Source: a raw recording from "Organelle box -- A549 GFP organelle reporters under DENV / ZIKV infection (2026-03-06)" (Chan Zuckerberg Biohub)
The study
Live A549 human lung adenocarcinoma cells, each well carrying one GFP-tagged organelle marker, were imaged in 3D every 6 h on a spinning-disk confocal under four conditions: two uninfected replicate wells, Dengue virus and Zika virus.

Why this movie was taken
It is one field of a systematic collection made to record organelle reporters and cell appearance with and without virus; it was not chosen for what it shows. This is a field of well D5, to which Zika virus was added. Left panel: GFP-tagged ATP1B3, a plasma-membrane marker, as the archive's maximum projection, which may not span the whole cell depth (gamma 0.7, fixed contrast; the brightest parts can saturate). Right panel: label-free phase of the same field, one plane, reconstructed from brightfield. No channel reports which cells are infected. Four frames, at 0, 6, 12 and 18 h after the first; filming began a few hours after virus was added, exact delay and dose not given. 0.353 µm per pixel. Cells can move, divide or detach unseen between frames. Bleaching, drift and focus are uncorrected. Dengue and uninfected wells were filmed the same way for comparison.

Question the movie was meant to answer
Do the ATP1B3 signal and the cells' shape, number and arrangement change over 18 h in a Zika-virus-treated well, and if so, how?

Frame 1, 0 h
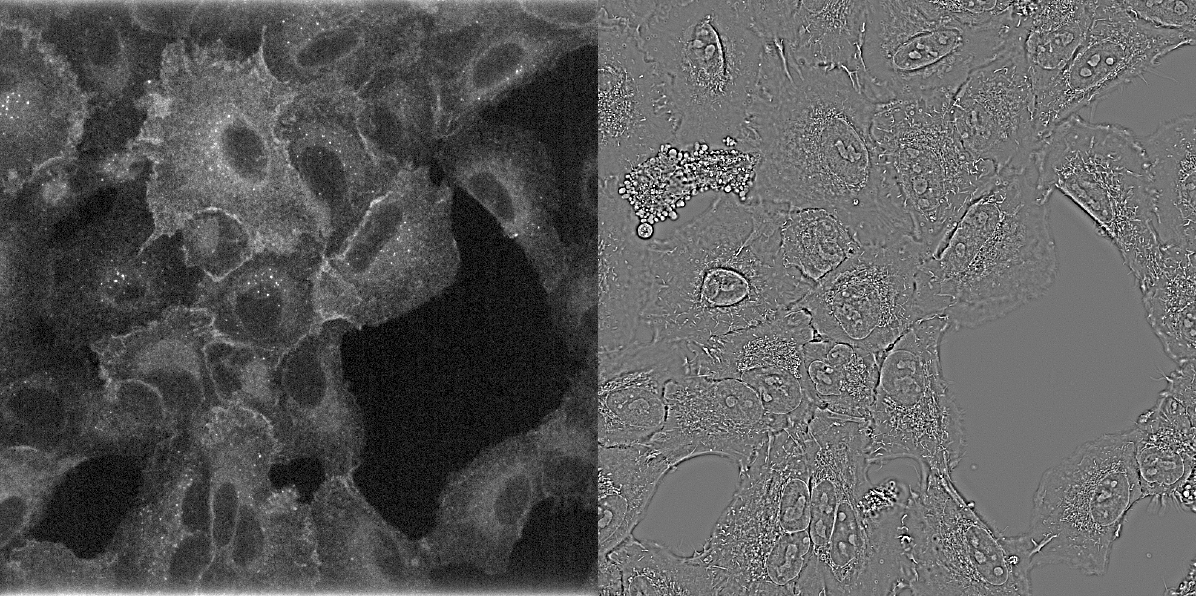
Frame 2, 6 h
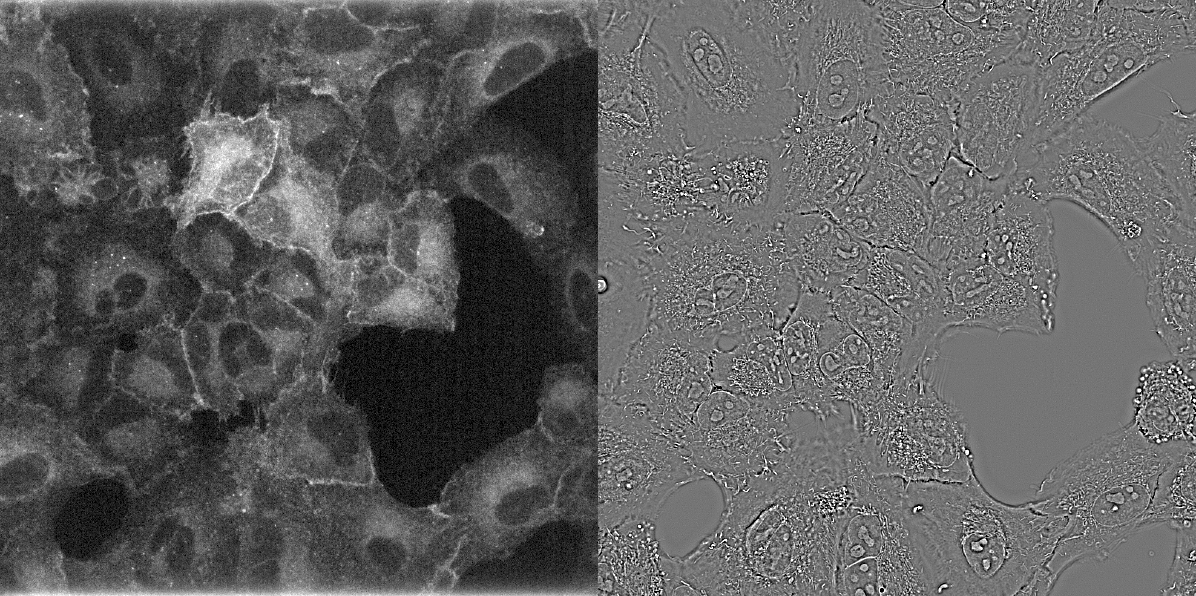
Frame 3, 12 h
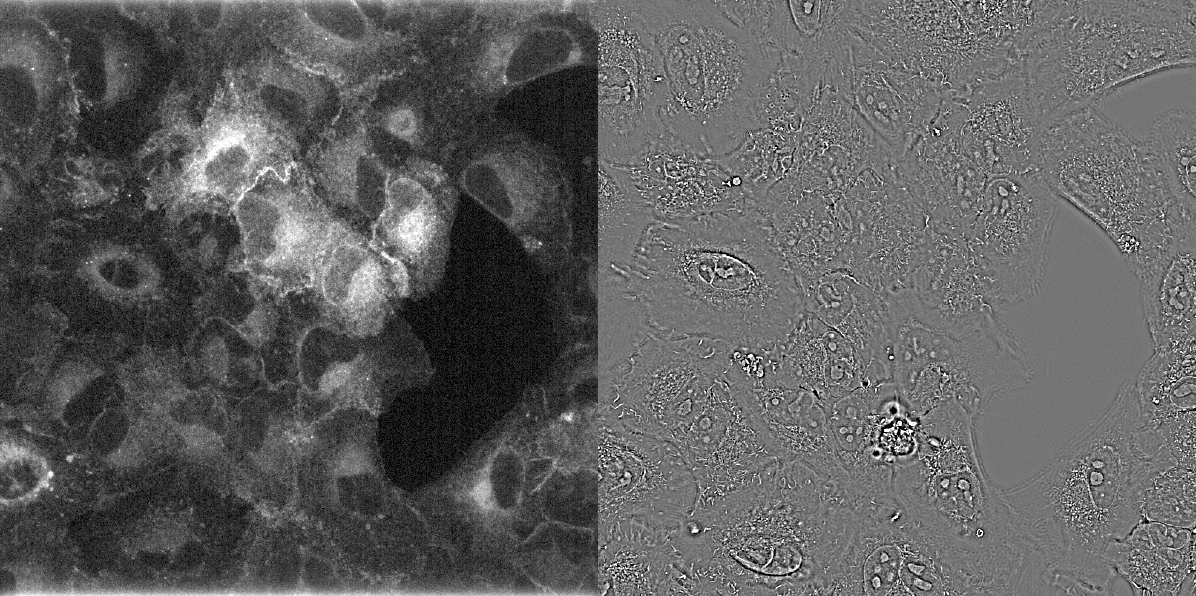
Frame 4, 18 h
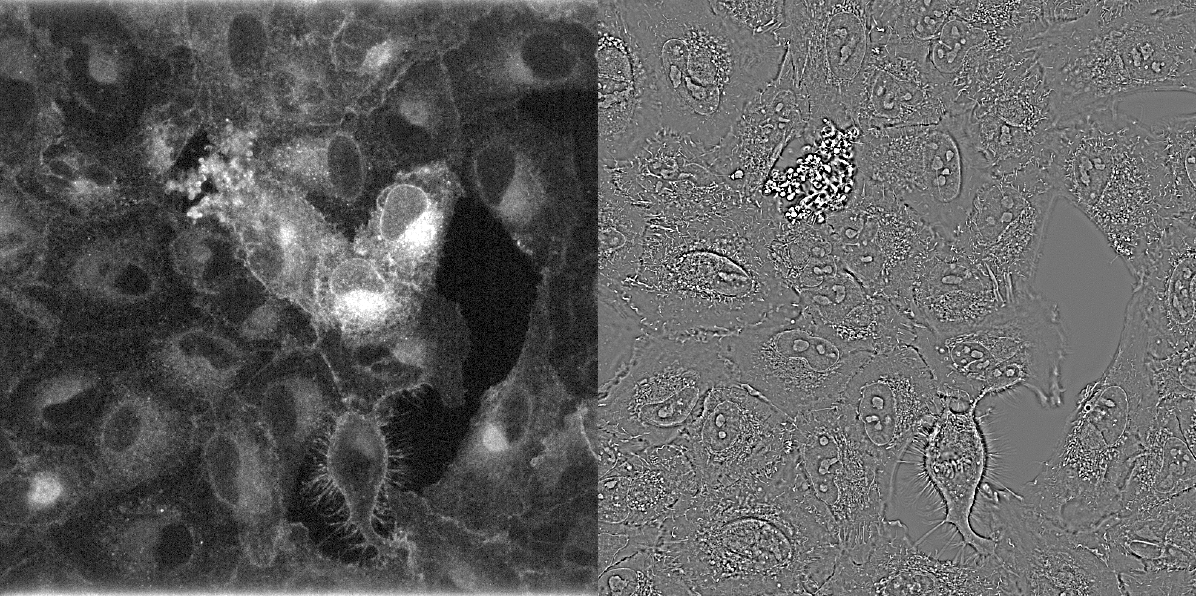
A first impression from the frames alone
Compact ATP1B3 pools also form in low-expressing cells. Frames: by 18 h several cells with weak surface signal carry one compact patch beside a dark nucleus, and neighbours of similar overall brightness do not. Inference: simple overload of the secretory pathway by the reporter should favour the brightest cells, so pools in dim cells weaken that explanation and leave virus-remodelled ER, Golgi compaction or cell-cycle state. The scattered pattern would fit infection of some cells only, but that is a guess.

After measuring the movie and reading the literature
Membrane reporter pools beside nucleus after virus
In Zika-treated lung cells, a protein meant to mark the cell surface gathers by 12–18 h into a compact patch beside the nucleus in a minority of cells, including some dim ones, while two uninfected fields show few such patches; brighter cells still tend to have more of them.

ATP1B3 is a sodium-pump beta subunit that should lie mainly at the cell surface. Which cells are infected, and what the pools are made of, cannot be tested here: there is no viral, ER or Golgi marker.

What is seen is clear. By 18 h in the Zika-treated field, single compact patches sit beside dark nuclei away from the bright cluster. One cell at the lower right probably goes from haze to a compact body over 18 h. Two of the places the first reader named are of middling brightness, not dim by measurement, but clearly dim cells at left and upper left also carry patches.

I counted blobs over their surroundings. Strong ones (>2.2-fold) go 1, 2, 8, 12 over time here and reach 10 and 13 in two other fields of the same well, 6 in one dengue field, and 1 in each of two uninfected fields. Scored per nucleus-like dark site, 35 of 168 Zika sites have a pool at 18 h, 9 of 37 dengue and 3 of 101 uninfected. At the same low signal over the nucleus the figures are 30 of 152, 8 of 34 and 2 of 77. So dim cells do form pools, and more with virus. 

Several results cut the other way. Pools are commoner at brighter sites (24 of 80 v 11 of 88; significant only in the main field), so reporter level does matter. One uninfected field has strong pools at 0 h (4 of 33 sites) that later decline. A narrow ring shrinks the Zika lead (8, 3, 9 against dengue 4 and uninfected 0, 0), and dimming an uninfected image raises its weaker dim blobs from 1 to 3–4. Sites are found automatically and include some non-nuclei.

Projection can make thick perinuclear cytoplasm look bright, and uninfected cells show this softly. The same projection and contrast there gave few compact pools at 18 h, so it is unlikely to be the whole cause; without stacks it cannot be excluded.

The likeliest cause is known biology. Zika and dengue gather ER into one perinuclear replication compartment of 50–300 µm² that rises from 16 h (PMC10754076); pools here have median areas of 77–106 µm². A related virus does so in A549 (PMC11915877), and the pump's beta subunit can be retained in the ER under stress (PMC7073107). That these pools are that compartment is inference; a compacted Golgi could look alike. No paper accompanies the data. What would be new is this surface protein as cargo. The test is viral dsRNA with ER and Golgi markers and surface ATP1B3 in the same cells, in replicate wells.

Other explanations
1) Golgi or recycling-endosome compaction with cargo stalled: for, juxtanuclear single patch; against, about 10 µm and smooth is large for a Golgi; not separable without markers. About 20%.
2) Reporter overload: for, pools favour brighter sites (24/80 v 11/88); against, at matched low signal Zika still exceeds uninfected (30/152 v 2/77). About 5% as sole cause; a contributor is likely.
3) Perinuclear thickness or rounding in a maximum projection: for, softer perinuclear brightness in uninfected cells, granular phase there; against, the same projection and crowding in controls gives few compact pools at 18 h. About 5% as sole cause.
4) Well difference, stress, density or cell cycle unrelated to virus: one well per virus, so not excluded; dengue well agrees with Zika. About 10%.

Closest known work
Nearest: PMC10754076 (opened): live imaging shows ER clusters merging into one perinuclear main replication compartment in Zika, also dengue, 50–300 µm², rising from 16 h. Same: shape, place, size, approximate timing. Differs: ER marker in HeLa, proven with viral proteins and dsRNA. Left as new: a plasma-membrane reporter, ATP1B3, in such a pool, not shown here to be that compartment.
PMC11915877 (opened): JEV NS1 concentrates ER near the nucleus, including A549; other virus, ER markers. 
PMC7708840 (opened): Zika forms a dense crescent-shaped perinuclear ER matrix with dsRNA; ER reporters, U87 cells. 
PMC10698153 (opened): proteome of Zika-remodelled ER from A549; no ATP1 hit in passages returned; its supplementary list not seen. 
PMC7073107 (opened): raised CO2 retains Na,K-ATPase beta subunit in ER of alveolar epithelial cells; no virus. 
PMC7363852 (opened): Na,K-ATPase inhibitors block Zika; passages returned say nothing on ATP1B3 location.

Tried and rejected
Peak over a 25-px background and core/ring ratio without a shape filter separated fields less well, since membrane, debris and gap edges scored; in a check uninfected2_8 had 17 and 12 peaks >2 at 0 and 6 h. The 18 h contrast was already there before filters (20, 17, 21 v 5, 1; dengue 7). Spearman of pool ratio against surround (−0.15, 0.01, −0.30 in Zika, −0.72 in uninfected1_5) is biased by its denominator and is dropped as evidence; the nuclear-signal proxy of a check replaces it and shows the opposite tendency. Searches for ATP1B3 with viruses and surface-protein retention in flavivirus infection gave no direct match.

